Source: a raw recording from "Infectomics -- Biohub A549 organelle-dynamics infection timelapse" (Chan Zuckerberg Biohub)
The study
The archive films live human lung adenocarcinoma cells (A549) carrying a fluorescent organelle reporter on Mantis, a combined label-free and light-sheet fluorescence microscope. With this marker it filmed uninfected, Zika-infected and dengue-infected wells.

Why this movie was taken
It is one of six Zika fields (MOI 5, well B2) in a systematic collection, not chosen for what it shows. Fields of one well may overlap, so they are not independent replicates. Top panel: fluorescence, green = G3BP1, a cytosolic protein that gathers in stress granules. A viral sensor (magenta) is listed, but this well shows only background there, so no channel reports which cells are infected. Bottom panel: label-free phase of the same field, one plane. There are 22 frames, 27.8 min apart, from 5 to 14.73 h after infection (taking the archive's 'hours post perturbation' as the first frame); 0.190 µm per pixel. Fluorescence is a projection that may not span the whole cell depth, shown with gamma 0.7 and fixed contrast; the brightest parts can saturate. Bleaching, drift and focus are uncorrected.

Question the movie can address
How do G3BP1 distribution and brightness, and the cells' shape, number and behaviour, change or stay the same over these hours in a Zika-exposed well?

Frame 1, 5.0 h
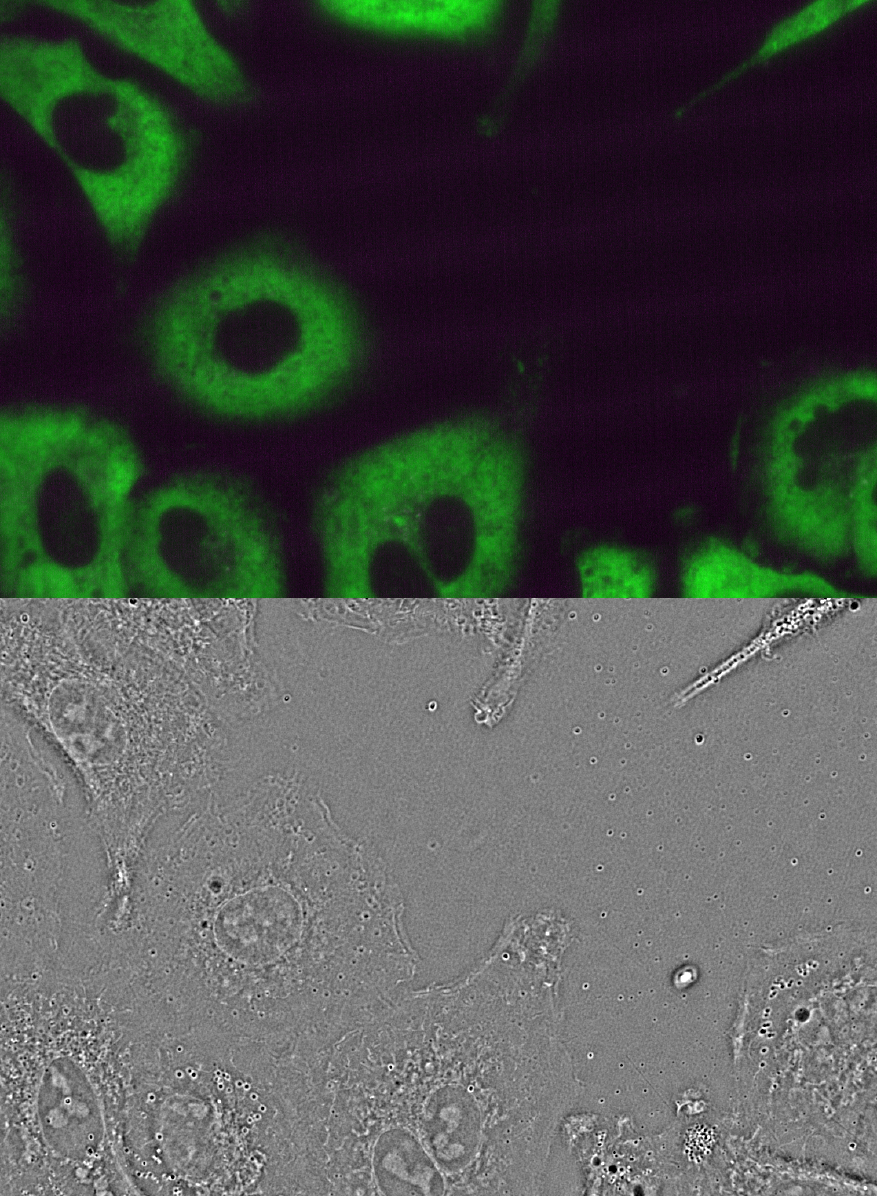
These A549 lung epithelial cells are at rest with respect to stress granules: G3BP1 is spread through the cytosol and stays out of the nuclei, which appear as dark ovals, notched in the upper-left cell. G3BP1 is an RNA-binding protein. In stressed cells generally, when translation initiation stalls, mRNA is released from polysomes and G3BP1 condenses with it into granules. Zika makes double-stranded RNA that can trigger this through PKR, but in other A549 work eIF2α phosphorylation appeared only after 12 h (PMC10653888), and Zika can also limit granule assembly (PMC6613768). Diffuse G3BP1 at 5 h is therefore expected whether or not a cell is infected, and no channel shows which cells are.

The cells look alive and spread. Phase shows intact nuclei with clear nucleoli, granular organelles around them, and thin lamellae reaching well beyond the visible G3BP1, probably because so little cytosol lies there. Cells border an open, cell-free area, and some extend narrow processes into it, so they have room to migrate. One cell near the lower edge seems to hold two nuclei, though two overlapping cells are possible. A few small bright specks lie beside those nuclei. The brightest has no counterpart in the viral-sensor channel, so it could be a minor G3BP1 cluster; a few fainter ones show signal in that channel and may be autofluorescent lysosomes. At the right, a cell's G3BP1 has a scalloped inner edge. The lobes hold as little G3BP1 as the nuclear interior, which suits a lobed nucleus better than vesicles beside it.

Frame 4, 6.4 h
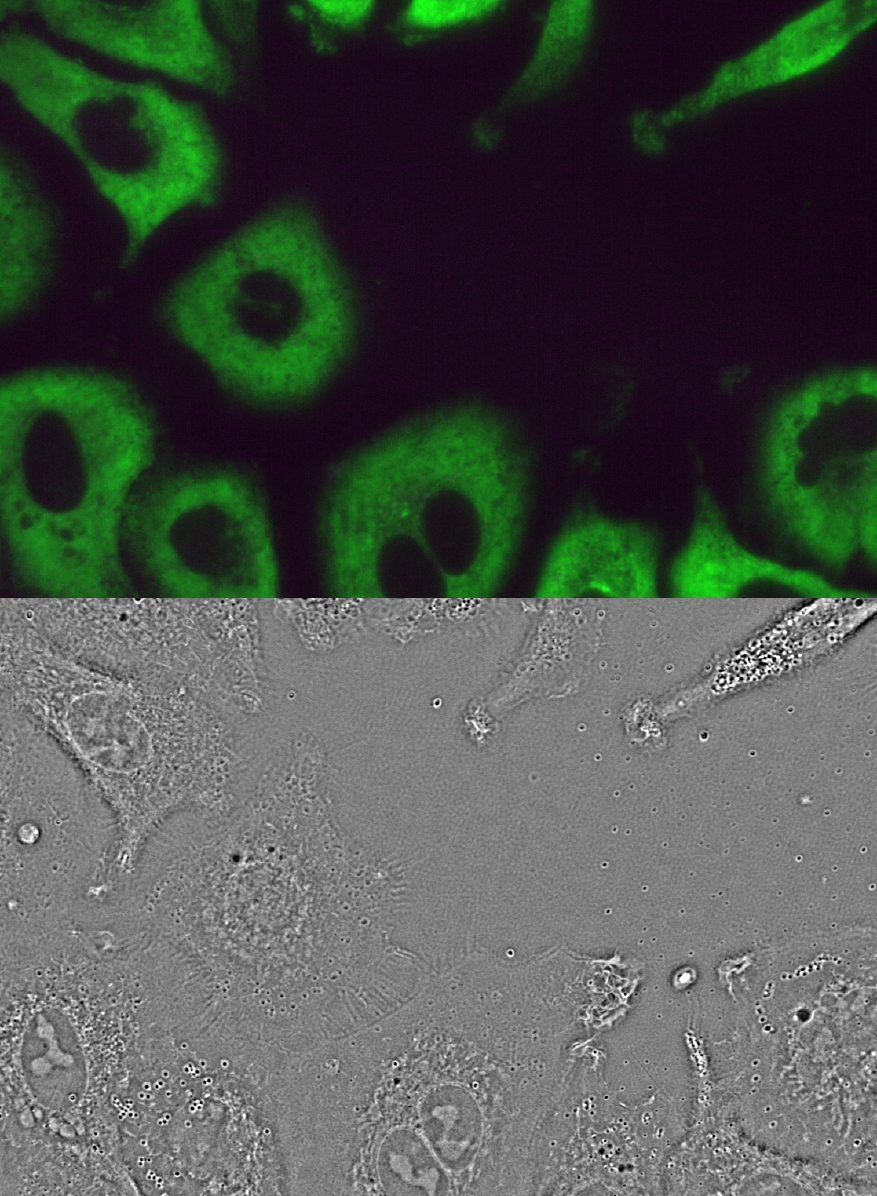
Cytosolic G3BP1 stays diffuse, so by 6.4 h these cells show no broad stress-granule response; either little translational stress is being sensed, or granule assembly is blocked. The few specks beside the paired nuclei persist without multiplying, which argues against a spreading response. Those nuclei stay together, supporting one binucleate cell.

The cells are instead busy moving. Ruffles come and go at their margins within single intervals, probably reflecting actin remodelling. The spindle-shaped cell advances into the open area behind a ruffled tip, and a neighbour at the lower edge sends up a narrow process.

The central cell's nucleus is changing. Its body turns angular, a faint G3BP1 streak appears across the nucleus at 5.5 h and strengthens, and by 6.4 h its nucleoli have faded in phase while neighbouring nuclei stay sharp, so focus alone does not explain it. Late G2 or prophase, with nucleoli dispersing and the envelope folding, is the likeliest reading; a simple fold remains possible for the streak.

The lower-left cell now shows several round, G3BP1-free vacuoles beside its nucleus, probably endosomes or macropinosomes. One was already present, and the cell's upward movement of about 11 µm brought others into view, so they cannot be pinned on Zika.

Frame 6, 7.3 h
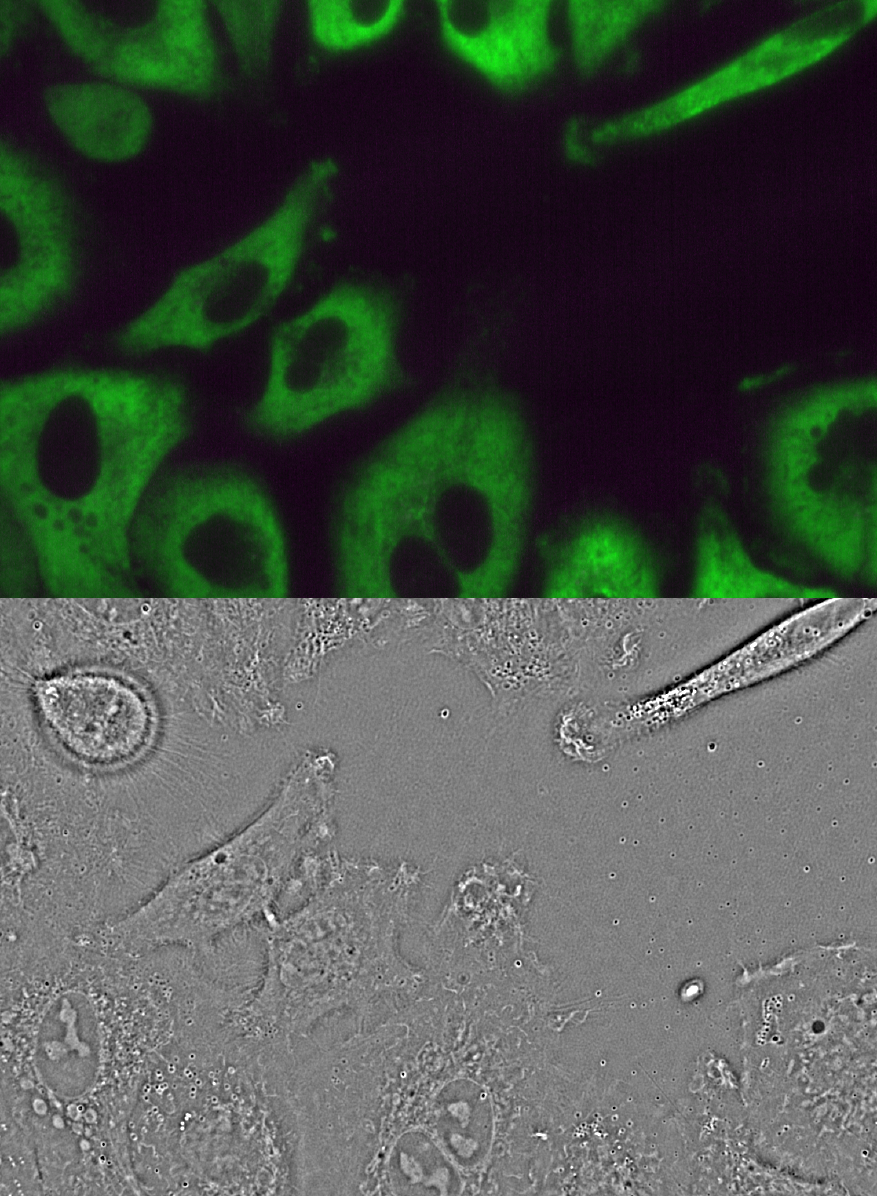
The central cell has divided, so at least this cell can complete the cell cycle in the Zika-exposed well. By 6.9 h it had become two rounded, pinched daughters. Retraction fibres and small G3BP1-containing remnants stayed attached around them, and a dark slit in one daughter probably marks condensed chromosomes excluding G3BP1. By 7.3 h both daughters have flattened and G3BP1 is again outside their nuclei, so the nuclear envelopes have re-formed. A bright spot where they meet in phase may be the midbody. The division supports reading the fading nucleoli and nuclear streak before it as late G2 or prophase.

The upper-left cell follows the same course: its nucleoli faded in phase at 6.9 h, and by 7.3 h it has rounded up, with radiating retraction fibres and G3BP1 spread through its interior. This suggests mitotic entry with the nuclear envelope broken down; early detachment is less likely without blebbing. Its dimmer G3BP1 probably reflects mixing into the nuclear space and limited projection depth.

Neither dividing nor interphase cells form clear stress granules.

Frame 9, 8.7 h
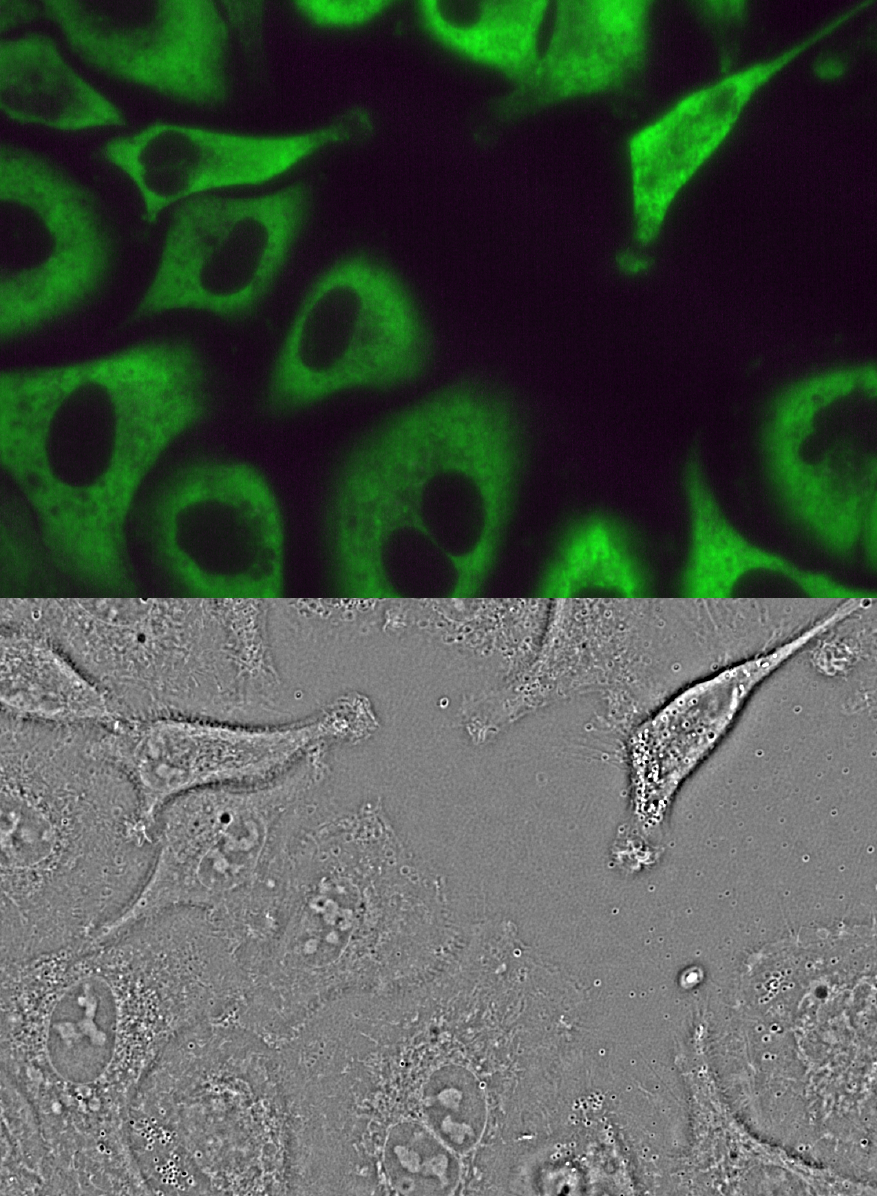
The upper-left cell has completed division too, confirming that its rounding was mitotic: two of the cells in view have now divided despite Zika exposure, though neither is known to be infected. By 7.8 h its two daughters were joined by a narrow bridge, and by 8.7 h they have spread and exclude G3BP1 from re-formed nuclei. The inner daughter has elongated and pushes a ruffled tip into the open area, so it polarised within an hour of separating.

The earlier daughters are further along, with smooth oval nuclei and several distinct nucleoli, suggesting resumed ribosome production in G1. The spindle-shaped cell paused and then turned, shortening its body and trailing a thin tail.

The lower-left cell's large vacuoles have shrunk or dispersed into smaller dark spots, which argues against progressive vacuolation, although focus could contribute. G3BP1 remains diffuse, and the specks beside the paired nuclei have not multiplied, so there is still no clear stress-granule response.

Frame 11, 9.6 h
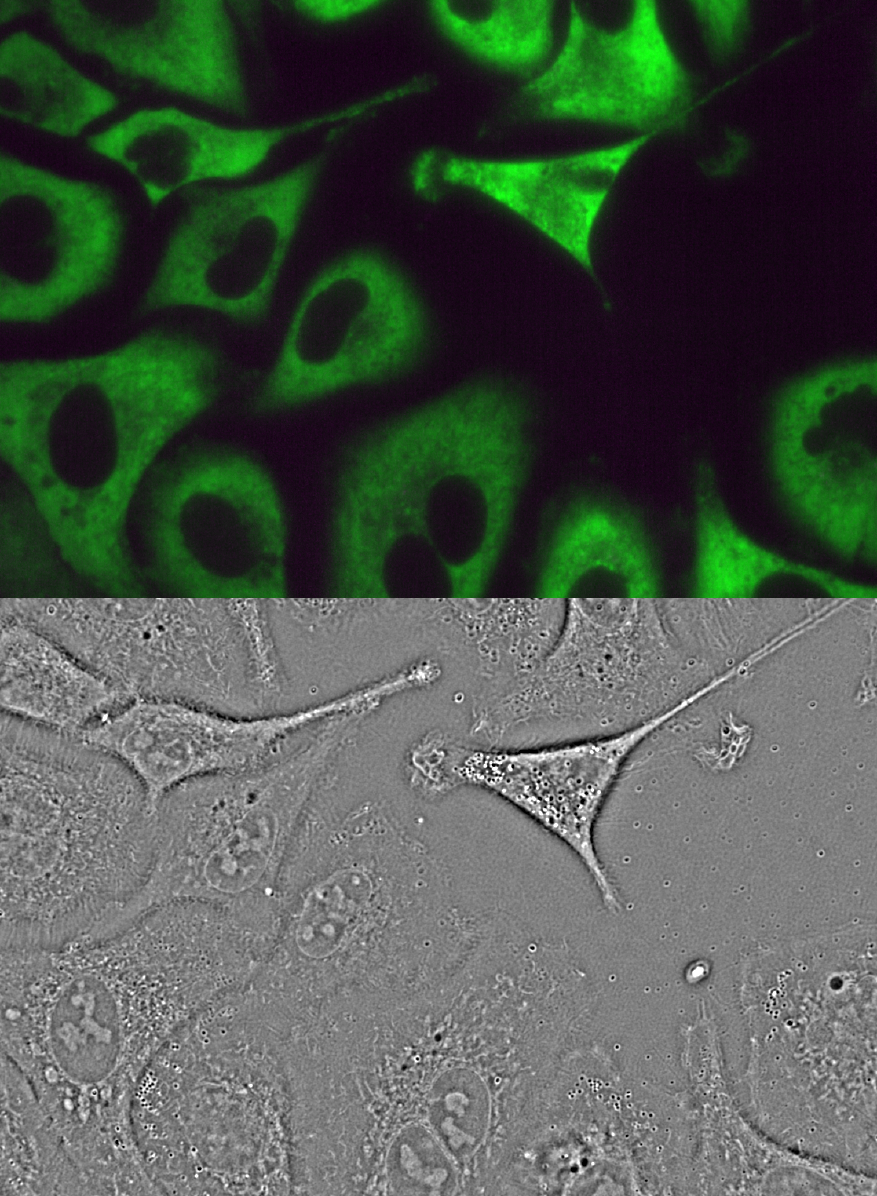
The spindle-shaped cell changes front: it abandons its downward leading edge and builds a new one toward the upper-left daughters. By 9.2 h a side process had sprouted while the old front narrowed; by 9.6 h the new process carries a ruffled tip and the old one is a thin tail, leaving the cell three-pointed. Its nucleus sits toward the long rear tail, with vesicle-rich cytoplasm ahead. Probably Rac-driven actin assembly has shifted to the new tip while contraction withdraws the losing one. Its brighter G3BP1 probably reflects a thicker body, and the mottling probably marks vesicles displacing cytosol.

The inner upper-left daughter has drawn its broad front into a longer, thinner process with a small tip, so its polarity persists although the ruffle has shrunk. Both central daughters' nuclei are dented on the side facing the organelle-rich cytoplasm: the upper one clearly, the lower one only slightly so far. The lower daughter has a few faint specks near the dent, perhaps in the centrosome-Golgi region. A dent in both sisters, two to three hours after mitosis, suits a shared post-mitotic arrangement of organelles.

These specks and those beside the paired nuclei remain tiny and sparse; G3BP1 is otherwise diffuse, so stress granules are still not evident at 9.6 h.

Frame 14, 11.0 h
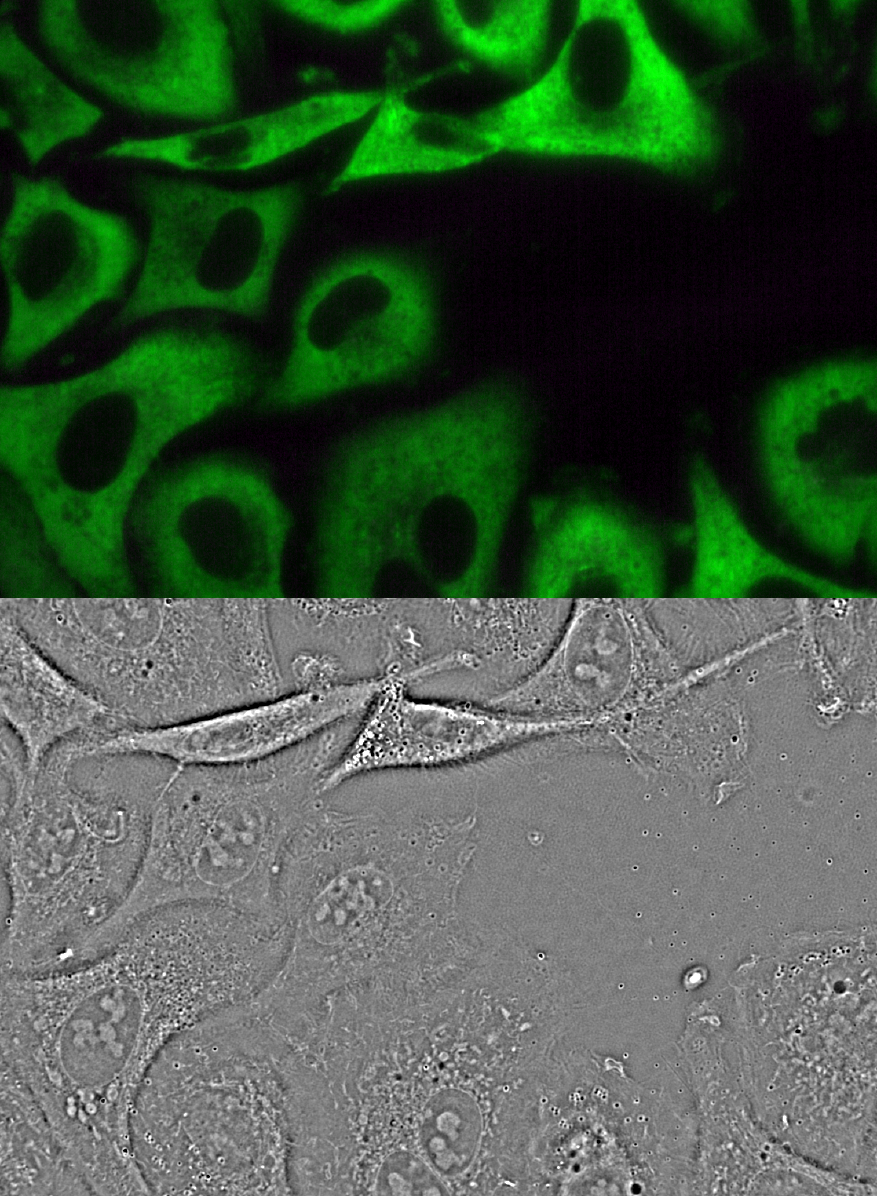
A third cell, at the left edge, appears to have passed through mitosis, so proliferation continues at 10-11 h in this well. It was spread at 9.6 h, then rounded with radiating retraction fibres at 10.1 h. By 10.6 h a smaller cell with G3BP1 excluded from its nucleus lay there, and it has since spread. Its sister is probably outside the field, since cytokinesis was not seen.

The spindle-shaped cell completes its change of front: its downward arm had retracted by 10.1 h, leaving thin retraction fibres. Its new front then met the inner upper-left daughter and spread sideways into two points with a concave edge between them. This could be contact inhibition of locomotion, in which touch locally suppresses protrusion, though adhesion or crowding could also reshape it. The upper-right cell meanwhile extends a broad lamella into the open area, overlapping the spindle cell's tail.

The lower central daughter's nuclear dent deepens over these frames into a clear bean shape facing the organelle-rich cytoplasm. G3BP1 remains diffuse. The specks by the bean-shaped nucleus no longer stand out, and those beside the paired nuclei, still visible at 10.6 h, have faded into the cytosol by 11.0 h. Stress granules would be expected to grow or multiply under continued stress, so this fading argues against them.

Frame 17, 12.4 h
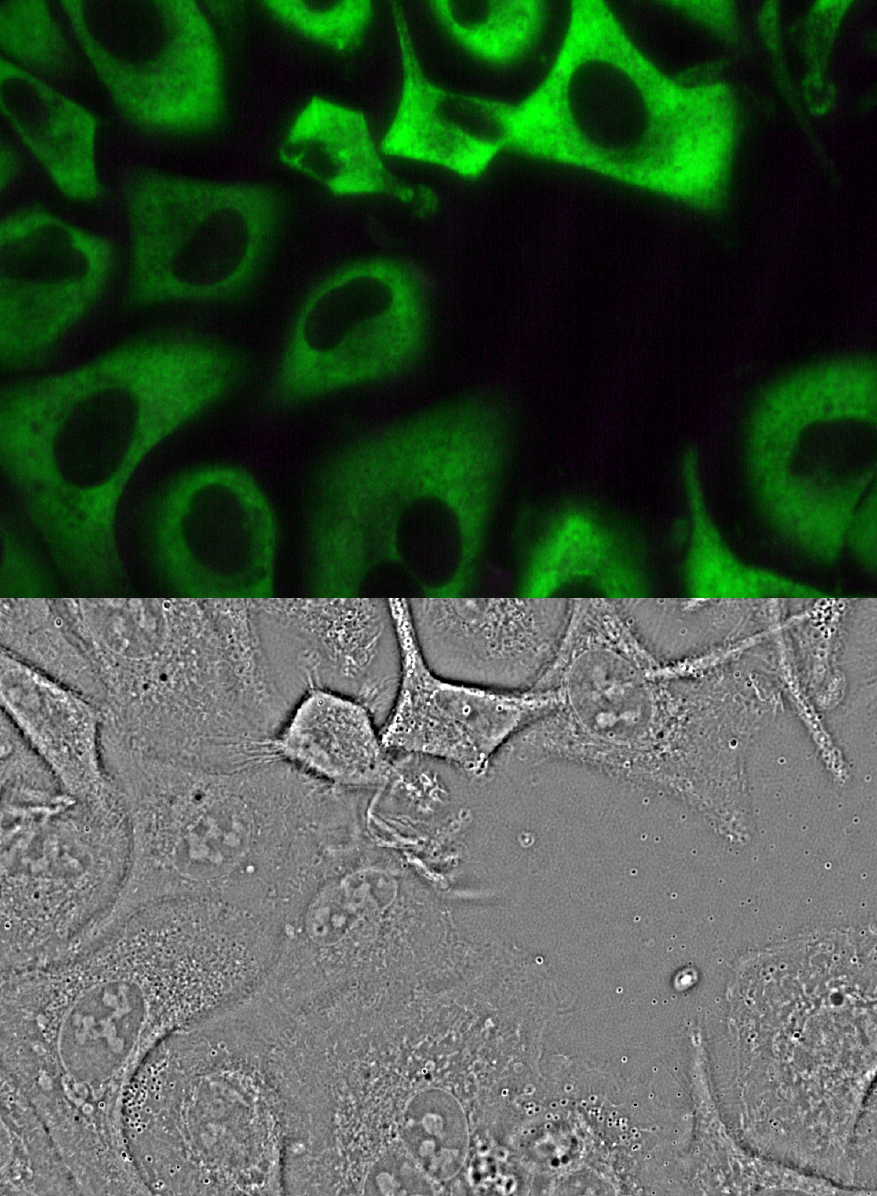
The two cells that met at 11.0 h reorganise and partly draw apart, which fits contact inhibition of locomotion better than before, though close apposition persists in phase and tension or crowding could contribute. The inner upper-left daughter loses its long spindle shape within one interval, by 11.5 h, then becomes a compact polygon with retraction fibres behind it. By 11.9 h it has a new ruffled or blebby tip facing the open area. Its uneven, bright G3BP1 and distorted nuclear outline probably reflect thickening and contraction; early injury cannot be excluded, but no clear stress granules form. The separate curved strand nearby is probably drifting material, not a cell process.

The spindle-shaped cell gives up its lower-left point and draws out a long process between the two cells above, so its polarity shifts again. The upper-right cell advances its lamella steadily into free space.

No new division is evident, and elsewhere G3BP1 remains diffuse and excluded from nuclei, so there is still no general stress-granule response at 12.4 h.

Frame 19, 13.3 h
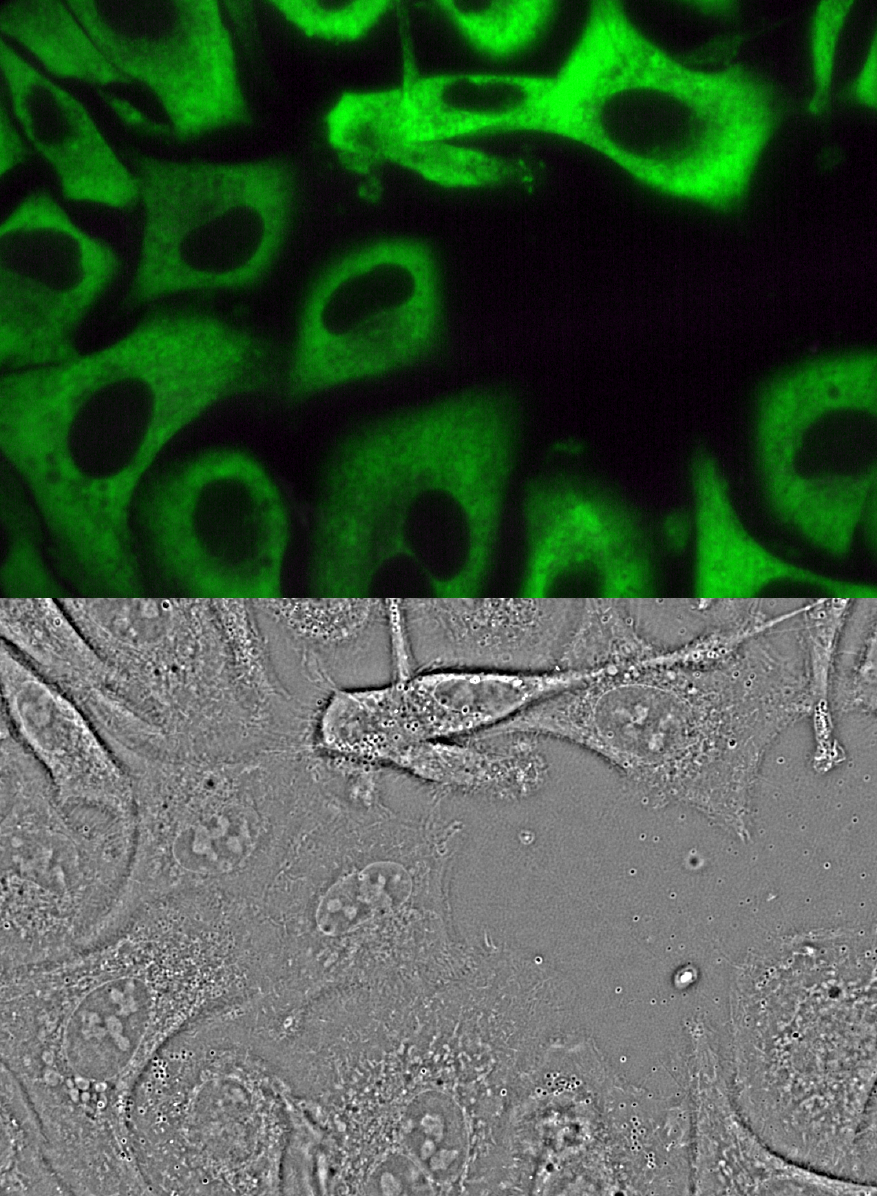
The inner upper-left daughter recovers from its contraction, so early injury now looks less likely. By 12.9 h it had respread into a long, two-ended shape with a clear oval nucleus excluding G3BP1. By 13.3 h its outer end has pulled in and a blunt, ruffled process extends toward the open area. Probably its rear contracts while actin assembly drives the front. The spindle-shaped cell flattens alongside into a streamlined body, its upward process thinned to a strand, and the two now overlap so closely that their borders are hard to assign. Renewed overlap weakens the contact-inhibition reading: their separation was brief.

The bean-nucleus daughter keeps a broad thin lamella at the gap, and a faint swirl in its G3BP1 beside the nuclear indentation fits organelles of the centrosome-Golgi region displacing cytosol.

A few small specks appeared in the inner daughter at 12.9 h, and some now lie at its process tip, more likely ruffles or vesicles than stress granules. Elsewhere G3BP1 stays diffuse, with no new division evident.

